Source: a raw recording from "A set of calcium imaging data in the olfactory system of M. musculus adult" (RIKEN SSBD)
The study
In vivo two-photon GCaMP imaging of sensory neuron cell bodies, their axon terminals in olfactory bulb glomeruli, and mitral/tufted cells, comparing activity during nasal airflow with activity during odors at several dilutions.

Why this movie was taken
It is one trial of a series that also includes increased-airflow trials; it was not chosen for what it shows and may be uneventful. It films olfactory bulb glomeruli in a living mouse, the signal probably from mitral/tufted cell dendrites (inferred). GCaMP (variant not recorded) brightens when calcium rises. Odor: amyl acetate 1:2000 (inferred from the file label). Artificial sniffing, one cycle per 0.6 s (inferred). Stimulus times are not recorded; onset near 43 s is inferred from other trials of the series, offset unknown. Both panels show the same 489 x 24 µm strip, 0.66 µm per pixel, enlarged 3x. Top: gray fluorescence, lightly smoothed. Bottom: dF/F against the mean of 36-41 s, 4 µm blur: black no change, red +30%, yellow +80%, white +150% or more, blue -25%, cyan -50%. 254 frames, 0.110 s apart, each the mean of 3 scans, cover 36.0-63.8 s of a 70 s recording. No motion or bleaching correction; detector offset not subtracted.

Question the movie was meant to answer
Does fluorescence along the strip change around the presumed odor period or with the sniff cycle, and if so where, when and in which direction?

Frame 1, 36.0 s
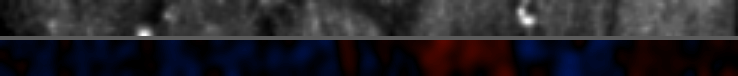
The strip crosses several olfactory bulb glomeruli, the round neuropil units where axons of sensory neurons expressing one odorant receptor excite the tuft dendrites of mitral and tufted cells. Here the mottled fluorescence probably comes from those dendrites, as GCaMP reports calcium entering through synaptic receptors and voltage-gated channels. The darker gaps are probably borders or vessels, and the two compact bright spots may be somata or dendrites rich in indicator.

In other work, sensory neurons respond to airflow pressure as well as odor, so each inhalation can drive glomeruli even in clean air, while periglomerular and short-axon cells inhibit the output neurons. The experiment asks how amyl acetate alters this airflow-paced activity: it could excite some glomeruli, suppress others, or shift their timing within the 0.6 s cycle.

The bulb is at presumed pre-odor baseline, but not silent or uniform. One glomerulus-sized territory, between a dark gap and the bright spot beside it, holds calcium modestly above its own 36-41 s mean, while most other neuropil sits slightly below. This territory may be at a high point of airflow-driven or spontaneous input. A single frame cannot separate these, nor exclude slight tissue movement, but a whole-territory rise favours shared glomerular input.

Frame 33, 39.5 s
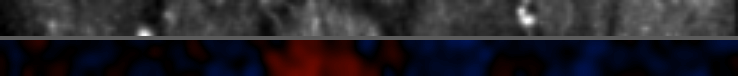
The glomeruli are already paced by the sniff in presumed clean air, each to its own degree. The central glomerulus, across the dark gap from the territory raised at 36.0 s, pulses once per 0.6 s; its crests grow from about +3% to +11% at 39.4 s, with troughs near -5 to -7% between them. The next glomerulus out, beside the other compact bright spot, pulses at the same interval, cresting at about +2 to +8% roughly 0.1 s earlier in the cycle. Airflow-driven sensory input, arriving with each inhalation, is the likeliest cause; in other work, sensory terminals and output neurons are often sniff-locked (PMC7378796). The growing crests suggest that the strength of this input, or the excitability of the tufts, drifts from cycle to cycle.

The territory raised at 36.0 s shows no clear sniff rhythm. It falls to its mean within about a quarter of a second, recovers to about +6% near 38.0 s, and is slightly low by 39.5 s.

Each pulse fills one glomerulus, as expected if its tufts share convergent axons. The bright spots hold position and neighbours differ in timing and strength, so tissue movement is an unlikely cause.

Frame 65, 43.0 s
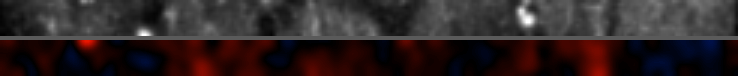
The central glomerulus fires its largest airflow-paced pulse so far, probably before odor arrives. Its calcium keeps cresting once per sniff, at about +10% at 40.1 s, +3% at 40.6 s, +9% at 41.3 s, +21% in its core at 41.8 s, +12% at 42.5 s and +5% at 43.0 s; only small patches pass +30%. These are successive sniff transients of unequal size, not one slow burst. Variable sensory drive, local excitability or periglomerular inhibition could set the size of each pulse. Odor that began earlier than inferred is possible, but the same rhythm since 36 s makes airflow likelier.

The glomerulus beside the other compact bright spot continues its own pulses, up to about +9%. The narrow band of neuropil beside a dark border gains small crests of about +5 to +10% from 41.2 s and reaches about +15% at 43.0 s, while the territory first raised at 36.0 s stays near its mean. A small spot that brightens only at 43.0 s, to about +30%, could be a single process or noise. Each glomerulus therefore has its own baseline range, widest in the central one, against which an odor response must be judged.

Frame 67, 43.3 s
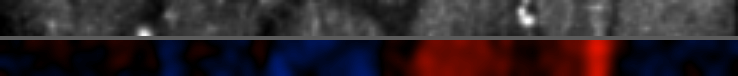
The glomeruli now diverge, at about the time odor is presumed to arrive. The territory first raised at 36.0 s, on one side of the dark gap, gains calcium almost as a unit: a faint rise at 43.1 s reaches about +14%, roughly half of the +30% level, by 43.3 s. The narrow neuropil band beyond the bright spot dips slightly, then climbs to about +25%. Such fast recruitment across a territory fits a synchronous volley of sensory input onto mitral and tufted tufts, perhaps the first inhalation carrying amyl acetate. Both rises exceed these territories' own earlier fluctuations, though the first is still smaller than the central glomerulus's airflow-paced pulses.

The central glomerulus meanwhile falls to about -5%. This is the depth and moment of an ordinary trough in its sniff cycle, just after its crest at 43.0 s, so inhibition from the excited neighbours need not be invoked. The glomerulus farther along is also at its trough.

The bright spots hold position, and opposite changes in neighbours argue against a uniform focus shift. Persistence over further sniffs would better identify odor.

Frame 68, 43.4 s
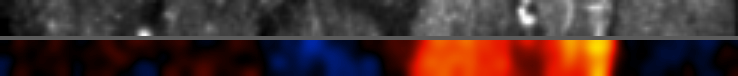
The two territories that began to rise at 43.3 s now fill with calcium abruptly, and this is the first excitation to exceed the baseline pulses of every glomerulus. Within one 0.11 s frame, the glomerulus beside the dark gap goes from about +14% to about +40%. The narrow band climbs from about +25% to about +65%, and the neuropil beside it, only about +10% a frame earlier, reaches +40%.

The near-simultaneous rise probably reflects a synchronous sensory volley, with glutamate depolarizing the tufts and external tufted cells perhaps amplifying it. Amyl acetate carried by an inhalation is the likeliest cause, the more so because the glomerulus beside the gap showed no clear sniff-paced pulses in presumed clean air. A strong airflow-driven volley remains possible until the response persists or repeats.

The increase stops sharply at the band's far border, suggesting glomerulus-specific input. The compact bright spot shows little proportional gain, perhaps because its resting fluorescence is high. The central glomerulus dips slightly further, to about -7 to -9%, still close to its ordinary sniff troughs, so these frames do not show clear inhibition from its excited neighbours.

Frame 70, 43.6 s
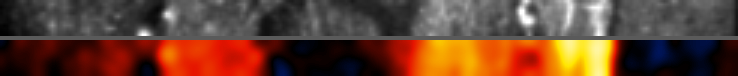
A third glomerulus now joins, about 0.1-0.2 s behind the first two territories. Beyond the central glomerulus, next to the other compact bright spot, neuropil near its mean at 43.4 s gains nearly 20% by 43.5 s and reaches about +35% by 43.6 s, several times its pre-odor sniff crests. It fills edge to edge, and a small bright structure at its border, perhaps a tufted-cell soma or thick dendrite, gains slightly more. Staggered, glomerulus-wide recruitment favours amyl acetate acting through receptors of different sensitivity; in other work, odor onset latency is glomerulus-specific and spans about 150 ms (PMC6397951). Slower local amplification could also explain the delay.

The early responders keep rising but decelerate: the glomerulus beside the dark gap reaches about +60%, and the narrow band passes +100%. The central glomerulus only returns to near its mean, at the moment when its sniff crest is due and at the low end of its pre-odor crests. Its recovery therefore neither rules out inhibition from its neighbours nor shows it, and weak excitation or scattered light could also contribute. Neuropil past the band stays slightly low, so recruitment remains selective.

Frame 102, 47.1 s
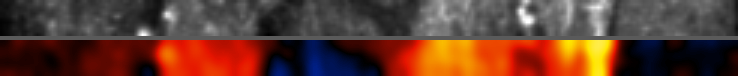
The excited glomeruli are re-driven by every sniff and hold their calcium between sniffs, over six cycles so far, which makes amyl acetate the likeliest cause. After the first crest the glomerulus beside the dark gap drops from about +60% to +40% at 43.8 s, then all three territories reach their maximum on the second odor sniff, near 44.0-44.2 s: about +80% in the glomerulus beside the gap, +65% in the third and +130% in the band. Each inhalation probably adds a sensory volley before calcium from the previous one has cleared. The crests then shrink unevenly, to about +58%, +37% and +86% near 47.1 s, the third losing most. In other work, glutamate release onto these tufts more often adapts than facilitates over repeated inhalations (PMC8059884); feedback onto axon terminals could contribute. A patch beyond the third glomerulus rises past +30% at 44-45 s and fades within about two seconds.

The central glomerulus keeps its own sniff rhythm, but at a sinking level: after a crest of about +11% at 44.2 s, its crests lie within a few percent of its mean and its troughs reach about -8%. This could be slow inhibition, reduced input or simply the end of its pre-odor burst.

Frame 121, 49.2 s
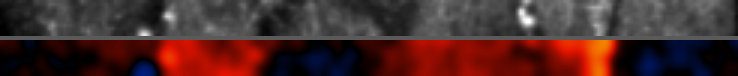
The excited glomeruli follow the 0.6 s sniff while their drive weakens. The glomerulus beside the dark gap crests at 47.1, 47.7, 48.3 and 48.9 s, falling from about +58% to +41%, with troughs near +20-25%. The narrow band crests within about 0.1 s of it, easing from about +86% to +77%, with troughs of about +42-56%. Each inhalation probably refreshes sensory drive, while slow calcium clearance and indicator decay keep the troughs above baseline; the falling crests suggest continuing adaptation or feedback inhibition.

The third glomerulus lags by about 0.1 s in every cycle: at 48.5 s it is still strongly raised while the glomerulus beside the gap has already ebbed. This matches its later recruitment and perhaps weaker or slower input. Its crests hold at about +37-44%, so it is not adapting in step with the others.

The central glomerulus also pulses, cresting 0.1-0.2 s after the glomerulus beside the gap. Its crests range from about -8% to +4% and its troughs reach about -12%, lower than before odor. The persisting rhythm does not suggest fast inhibition from its neighbours, although slow inhibition, reduced input or out-of-focus light could shape its level.

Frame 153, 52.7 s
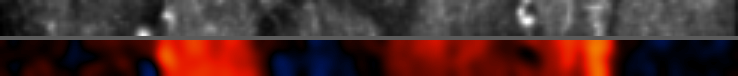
Odor-driven input continues sniff by sniff, and its overall decline slows, as expected if adaptation and feedback inhibition approach a steady level. The glomerulus beside the dark gap swings between crests of about +33-43% and troughs of +15-21%. The third glomerulus swings almost identically, from crests of about +43% easing to +35% down to troughs of +13-19%, still about 0.1 s later in the cycle. The narrow band crests at about +77% at 49.5 s and +57% at 52.5 s, its troughs slipping from about +43% to +34%. The third glomerulus, well below the one beside the gap early in the response, has thus become its equal at the crests, because it lost less over this later period. Glomerulus-specific adaptation or inhibition could explain this.

Neuropil beyond the third glomerulus is re-excited at 49.5 s, to about +20% with patches near +40%, lingers until about 50.7 s and then weakens, so its drive varies more than that of the main responders.

The central glomerulus stays on average about 5-7% low, but still pulses each sniff, with crests up to about +3% and troughs to -12%. Slow inhibition, reduced input and slight bleaching remain plausible. Nothing yet marks odor offset.

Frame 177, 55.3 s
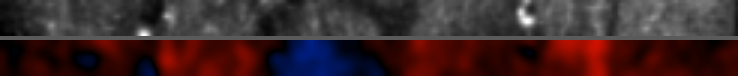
The odor-excited glomeruli are still being driven sniff by sniff. Crests come at about 53.0-53.1, 53.7-53.8, 54.35 and 54.9-55.0 s, one 0.6 s cycle apart. The glomerulus beside the dark gap swings between about +12-20% and +31-41%, the third between +12-17% and +28-33%, and the narrow band between +25-31% and +50-59%. The swings are as regular as earlier while the mean level has fallen to roughly half of its early value, so inhalation-locked volleys persist although the response has adapted or is held down by inhibition.

The last crests, at 54.35 and 54.9 s, are as high as or slightly higher than those just before, and neuropil beyond the third glomerulus joins briefly at 54.9 s, so input is not simply fading. At 55.3 s the band and the glomerulus beside the gap sit at about +20% and +9%, slightly deeper than preceding troughs, which alone does not prove odor offset.

The central glomerulus remains several percent low on average, pulsing to about +2% at 53.3 s and +1% at 54.5 s, soon after its neighbours crest; this again argues against fast inhibition from them. Neuropil past the band, quiet until now, begins a slight rise from about 54.6 s, reaching +5-7%.

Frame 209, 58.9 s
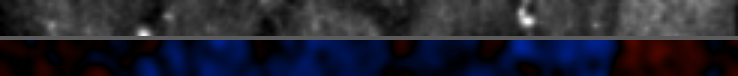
The odor-excited glomeruli lose their drive, so amyl acetate probably stopped near 55.0-55.5 s. The glomerulus beside the dark gap and the narrow band decay without another crest, to their means by about 55.9 s, then lie about 5% and 8% low. The third makes one last reduced crest, about +19% at 55.6 s, and then returns to small sniff pulses around its mean like those before odor. Bleaching could explain much of the flat undershoot, since the compact bright spots also end about 3-5% low; adaptation or lingering inhibition could add to it.

The central glomerulus rebounds as the odor response ends. It pulses once per sniff to about +17% at 56.2 s, +12% at 56.9 s and +13% at 57.4 s, higher than at almost any time during odor, before sinking below its mean by 58.9 s. Bleaching cannot cause a rise, so this favours relief from a slow, odor-linked suppression, though a chance bout like that at 41.8 s remains possible.

Neuropil past the band also becomes active, pulsing every 0.6 s to about +12-16% between 55.9 and 57.8 s, nearly half a cycle out of step with the central glomerulus. The two are probably driven at different phases of airflow. Its activity lapses by 58.6-58.9 s.

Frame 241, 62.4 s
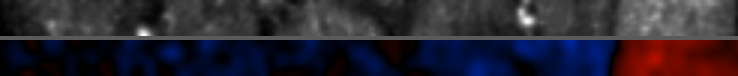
The neuropil past the band resumes sniff-paced activity several seconds after presumed odor offset. After a lull to about its mean near 59.2 s, its calcium pulses once per 0.6 s, cresting at about +12% at 59.5 s, +17% at 60.2 s with small patches above +30%, then +11-14% in each later cycle to 62.4 s, with troughs of about +3-6%. The excess stops sharply at the dark border, while the band beside it stays steadily about 8% low, which fits separate glomerular input better than a uniform focus change.

Pulsing at every sniff after a lull does not fit a single off-rebound. Airflow-driven input whose strength varies over seconds is likelier, perhaps made stronger by release from odor-evoked inhibition.

The glomerulus beside the dark gap and the band show no new sniff pulses, supporting odor offset, and their small steady deficit resembles bleaching. The third glomerulus keeps small pulses of about -6 to +6%, as in clean air before odor. The central glomerulus pulses at a low level near 59-60.6 s, with crests around -4% and troughs to -9%, then crests at about +6% at 61.6 s. It can therefore sit as low without odor as it did during odor.

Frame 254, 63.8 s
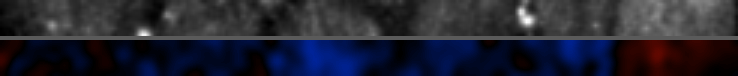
The neuropil past the band ends its latest bout of sniff-paced activity, so its airflow-driven input again weakens for a few cycles rather than settling at a raised level. From about +14% at 62.4-62.6 s it drops to +4% at 62.8 s, gives only a weak crest of about +6% at 62.9 s, reaches its mean by 63.4 s and makes another weak crest near 63.7 s. The 0.6 s pacing persists while the pulses shrink, which points to weaker drive or excitability rather than a change of rhythm.

The glomerulus beside the dark gap and the narrow band stay flat, about 5% and 8% low, at every sniff phase. This supports amyl acetate having ended; bleaching or adaptation may keep them low. The third glomerulus continues faint sniff pulses, from about its mean down to -9%.

The central glomerulus crests at about +5% at 62.8 s and -3% at 63.4 s, then ends about 10-11% low. With its neighbours quiet, that low cannot reflect their concurrent excitation; a sniff trough, reduced ongoing input, lingering inhibition or bleaching remain possible.

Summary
In each olfactory bulb glomerulus, sensory axons carrying one receptor type excite mitral and tufted tufts, while local interneurons restrain them. The GCaMP signal here probably reports calcium in those tufts. Before presumed odor the central glomerulus and the third one already pulsed once per 0.6 s sniff, usually below +10% but up to about +20% in the central one at 41.8 s, probably from airflow-driven input. From 43.1-43.4 s the glomerulus beside the dark gap and a narrow neuropil band filled with calcium, and the third glomerulus followed 0.1-0.2 s later. They peaked on the second odor sniff, near 44.0-44.2 s, at about +80%, +130% and +65%. They were then re-driven by every sniff while declining unevenly, probably through adaptation and feedback inhibition. The central glomerulus kept its rhythm at a level several percent low. Excitation ended by 55.9 s; the central glomerulus then rebounded for about two seconds, and neuropil past the band pulsed with the sniff in bouts until near the end.

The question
Yes, on both counts. Around presumed odor onset, three territories clearly gained calcium (43.3-43.6 s), stayed raised for about 12 s, and were near their means by 55.9 s. Sniff-locked change is also clear: a 0.6 s rhythm runs through the excited territories during odor, through the central and third glomeruli before, during and after it, and through neuropil past the band after offset, nearly half a cycle out of step. The glomerulus beside the gap shows no clear rhythm outside the odor period. The central glomerulus averaged about 4-7% low in its core during most of the odor period and about +5% just afterwards, which suggests weak suppression, but it was as low again at 58.2-60.6 s without odor. In one increased-airflow trial of the same strip, the central and third glomeruli rose most, to about +60%, while the band reached about +35% and the glomerulus beside the gap only about +13%. Their responses here are therefore unlikely to be airflow alone. Stimulus and inhalation times are unrecorded, so absolute sniff phase stays unknown, and there is one trial of each kind.

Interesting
1. The third glomerulus rose 0.1-0.2 s after the first two and then lagged the glomerulus beside the gap by about 0.1 s in each cycle. In the airflow trial it was among the first to rise, so it is not simply slow; lower sensitivity to this odor is a likelier reason. The lag is fairly sure, its cause is not. Repeat trials across dilutions with recorded sniff times: a sensitivity lag should shorten with concentration.

2. The central glomerulus, strongly excited by increased airflow, stayed low during odor and rebounded to about +17% at 56.2 s. Its crests followed its neighbours' crests, which argues against fast inhibition from them. Slow inhibition or reduced sensory input could explain it; in other work, suppressed tufts nearly always showed suppressed glutamate input too (PMC8059884). The rebound is sure, but its link to odor is only moderately so. Compare blank trials, image its sensory axon terminals, and block GABA receptors locally.

3. Neuropil past the band, nearly silent and without clear sniff pulses through most of the odor period, began to rise slightly at 54.6 s, before the main responses ended, and then pulsed to about +12-17%. Release from inhibition or variable airflow input could explain this. The pulses are sure, but their link to odor is weak. Vary odor duration, and include no-odor trials, to see whether they follow offset.

